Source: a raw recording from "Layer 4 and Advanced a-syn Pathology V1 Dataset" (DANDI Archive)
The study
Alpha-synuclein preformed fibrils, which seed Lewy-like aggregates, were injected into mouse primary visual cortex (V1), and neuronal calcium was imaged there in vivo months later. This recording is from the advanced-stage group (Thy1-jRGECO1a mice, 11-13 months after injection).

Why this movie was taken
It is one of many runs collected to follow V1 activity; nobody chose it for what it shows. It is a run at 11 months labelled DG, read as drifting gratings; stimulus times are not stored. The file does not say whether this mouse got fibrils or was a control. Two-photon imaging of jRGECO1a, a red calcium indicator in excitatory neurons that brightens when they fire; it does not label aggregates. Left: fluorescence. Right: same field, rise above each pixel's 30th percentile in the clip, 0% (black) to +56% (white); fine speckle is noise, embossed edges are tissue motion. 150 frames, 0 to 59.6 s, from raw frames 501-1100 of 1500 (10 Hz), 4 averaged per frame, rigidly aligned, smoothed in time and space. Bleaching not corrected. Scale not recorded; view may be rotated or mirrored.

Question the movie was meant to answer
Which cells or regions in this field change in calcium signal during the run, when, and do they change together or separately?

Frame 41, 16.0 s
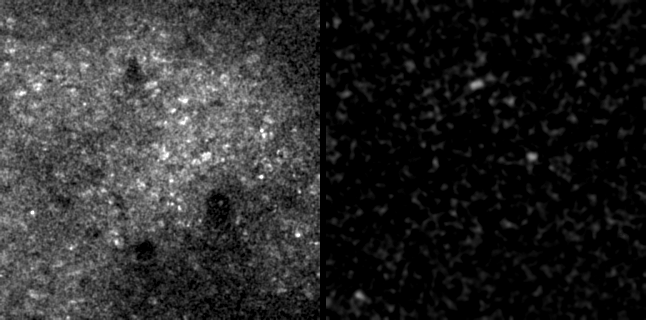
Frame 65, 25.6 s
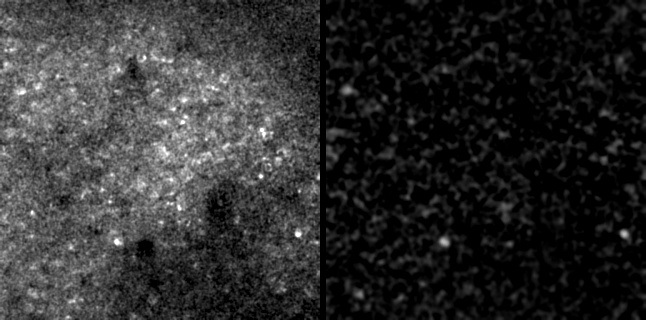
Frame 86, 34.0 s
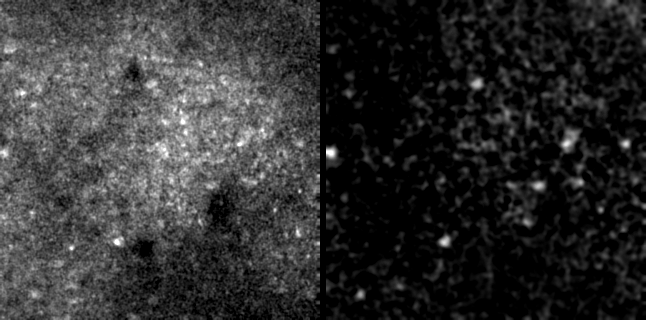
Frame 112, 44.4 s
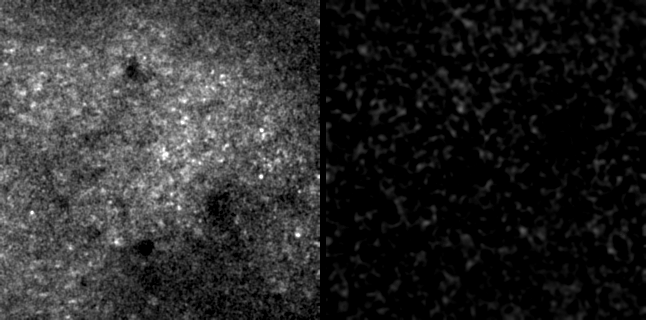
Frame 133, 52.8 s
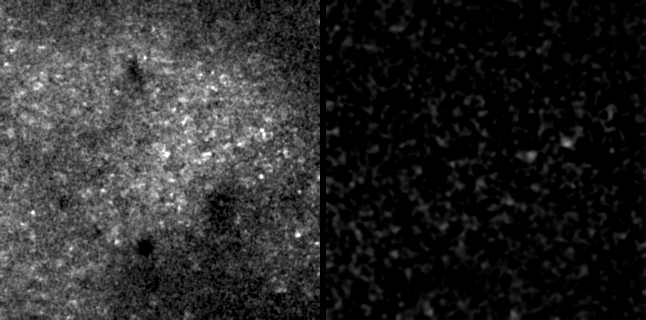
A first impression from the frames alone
Individual neurons reappear after 32 s, or eight beats, as if a fixed sequence of stimuli repeats. Seen: one site is active at 11.2, 23.2, 31.2, 43.2 and 55.2 s, so two of its events recur 32 s later (11.2 to 43.2, 23.2 to 55.2). A corner site stands out at 15.2 and again at 47.6 s, and an edge site at 18.4 and again at 50.8 s. Both match the same lag within a frame, although each also has other events. Inference: eight stimuli in a fixed order would recall the same subset every eighth beat. The first site answers at beats 3, 6, 8, 11 and 14, not at beats four apart, so if the order were evenly stepped directions it would not have simple two-lobed orientation tuning. A fixed shuffled order, or a site that pools several processes, would also fit.

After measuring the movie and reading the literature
Some V1 cells return after eight beats
In a mouse visual cortex that brightens about every 4 seconds, the cells that stand out on a given beat tend to stand out again 32 seconds (eight beats) later, clearly in 2 of 5 grating movies (two mice), as expected if about eight visual stimuli were shown in a fixed repeating order.

What cannot be tested comes first. Stimulus times are not stored, and the clip is under two 32-s cycles, so neither the stimulus order nor a third return could be checked.

The field brightens every 4.0 s, and a different handful of cells stands out on each beat. The first reader proposed that the handful returns eight beats later. Of three sites offered, one supports this: site A is strong at about 11, 23 and 55 s and weaker at 31 and 43 s. The corner site repeats better at 24 s, and the edge site is mostly weak and prefers 24 and 36 s.

The population is better evidence. Among 87 sites found blindly, the activity pattern is most alike at 32.0 s against shuffled beats. Dropping the named sites, splitting the sites or regressing out motion leaves it in place. Forty-seven of 87 sites prefer 32 s to one beat either side, where 29 are expected by simple chance. It is a bias, not a replay: 15 of 87 are individually significant, and some response windows miss it (7 of 30 at p>0.05).

In mouse 1165 the same measure ranks 32.0 s first of 91 lags, 74 of 131 sites prefer it, and it is significant in 29 of 30 windows. Single cells there overlay on the next cycle. The other three grating runs are inconclusive: 11, 14 and 8 of 30 windows, with near-chance numbers of sites preferring 32 s. One of these is a second run of the present mouse. The spontaneous run shows no lag-8 effect in 30 windows, but planted repeats show it would miss small ones, and it has slow structure of its own near 27 s, so shuffle p values are generous.

What is seen is recurrence of cells after eight beats in 2 of 5 grating runs. What is inferred is the cause: about eight stimuli in a fixed order driving selective neurons. That ordinary account is likely for the two clear movies. For the rest, weak responses or a different order cannot be told apart. The order itself is unresolved: beats four apart are not especially alike, and a hint that beats three apart are alike is partly shared by the spontaneous control.

Temporal averaging and smoothing act over about a second and cannot make a 32-s lag; the short excerpt does limit the test. The nearest opened paper, PMC6181368, already shows repeatable responses to eight directions with this indicator line. What remains is practical: a stimulus cycle may be recoverable from some runs archived without a log. Nothing bears on fibril pathology, since treatment is not recorded.

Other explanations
1. Chance recurrence among hand-picked sites. Explains the corner and edge sites. For the population it would have to produce the same lag in two mice. About 0.06.
2. Order shuffled anew in each block of eight: predicts no specific lag-8 excess. Against it, 6 of 6 beat pairs positive in 1165 and 6 of 7 in the main movie after motion regression. It remains open for the three unclear runs. About 0.03 for the two clear ones.
3. Slow spontaneous ensemble cycling near 32 s. Slow structure does exist in the spontaneous run, at about 27 s, but it would need to fall on whole beats in two mice. About 0.04.
4. Brain motion or processing. Residual shifts (SD about 0.2 px) have 32-s autocorrelation of only -0.02 and 0.11 in the main movie, and the effect survives regression. Light leak from the display cannot select cells. About 0.02.
5. An eight-item cycle in which properties other than direction vary: a variant of the main explanation, not separable here.

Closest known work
Nearest, opened: PMC6181368 (passages). Thy1-jRGECO1a mice, V1 two-photon, gratings in 8 directions, five trials superimposed for single cells. Same indicator and kind of response; it used known stimuli. Left as new: only that a repeat period can be recovered without a stimulus log, in 2 of 5 archived runs.
PMC6448874 (passages opened): mouse V1, 8 directions, five repeats, 3 s grating plus 5 s gray, order random in each repeat; such a design would not give a fixed lag.
PMC9981605 (passages opened): predictable rotating against random grating sequences in V1; 4 Hz, 30-degree steps, no 32-s cycle.
PMC8643497 (passages opened): fibril-seeded mice, cortical calcium imaging; the passages read concern whisking, not gratings.
PMC8397766 and PMC10849505: search listings only, not opened; leads on stable grating responses and learned sequences.

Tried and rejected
- Relying on the three named sites: 1 of 3 holds.
- Motion and the global beat as cause: regressed out, effect stays.
- Counting 1223 and 1166 as replicates on single windows: over 30 windows they are inconclusive.
- The second run of 1127 as a replicate: p 0.01 or 0.69 by window, 8 of 30 windows.
- A shared starting stimulus across mice: similarity matrices of main and 1165 correlate at 0.51, but other rotations give up to 0.53.
- Similar stimuli four beats apart: lag-4 similarity is low or unremarkable, so there is no support for evenly stepped, two-lobed tuning.
- Similar stimuli three apart (modulo 8): pooled lag-5 z 3.9 in grating runs, but lag 3 is only 0.4, and the spontaneous run gives z 2.2 on one version. Not claimed.
- Raw data could have shaped it as follows. Four-frame averaging and 1-2-1 smoothing blur time by about a second and cannot create a 32-s lag; the peak is present with and without my detrending. Excerpting is the real limit: it leaves seven beat pairs at lag 8. The percentile baseline is fixed per pixel and cannot produce periodicity.

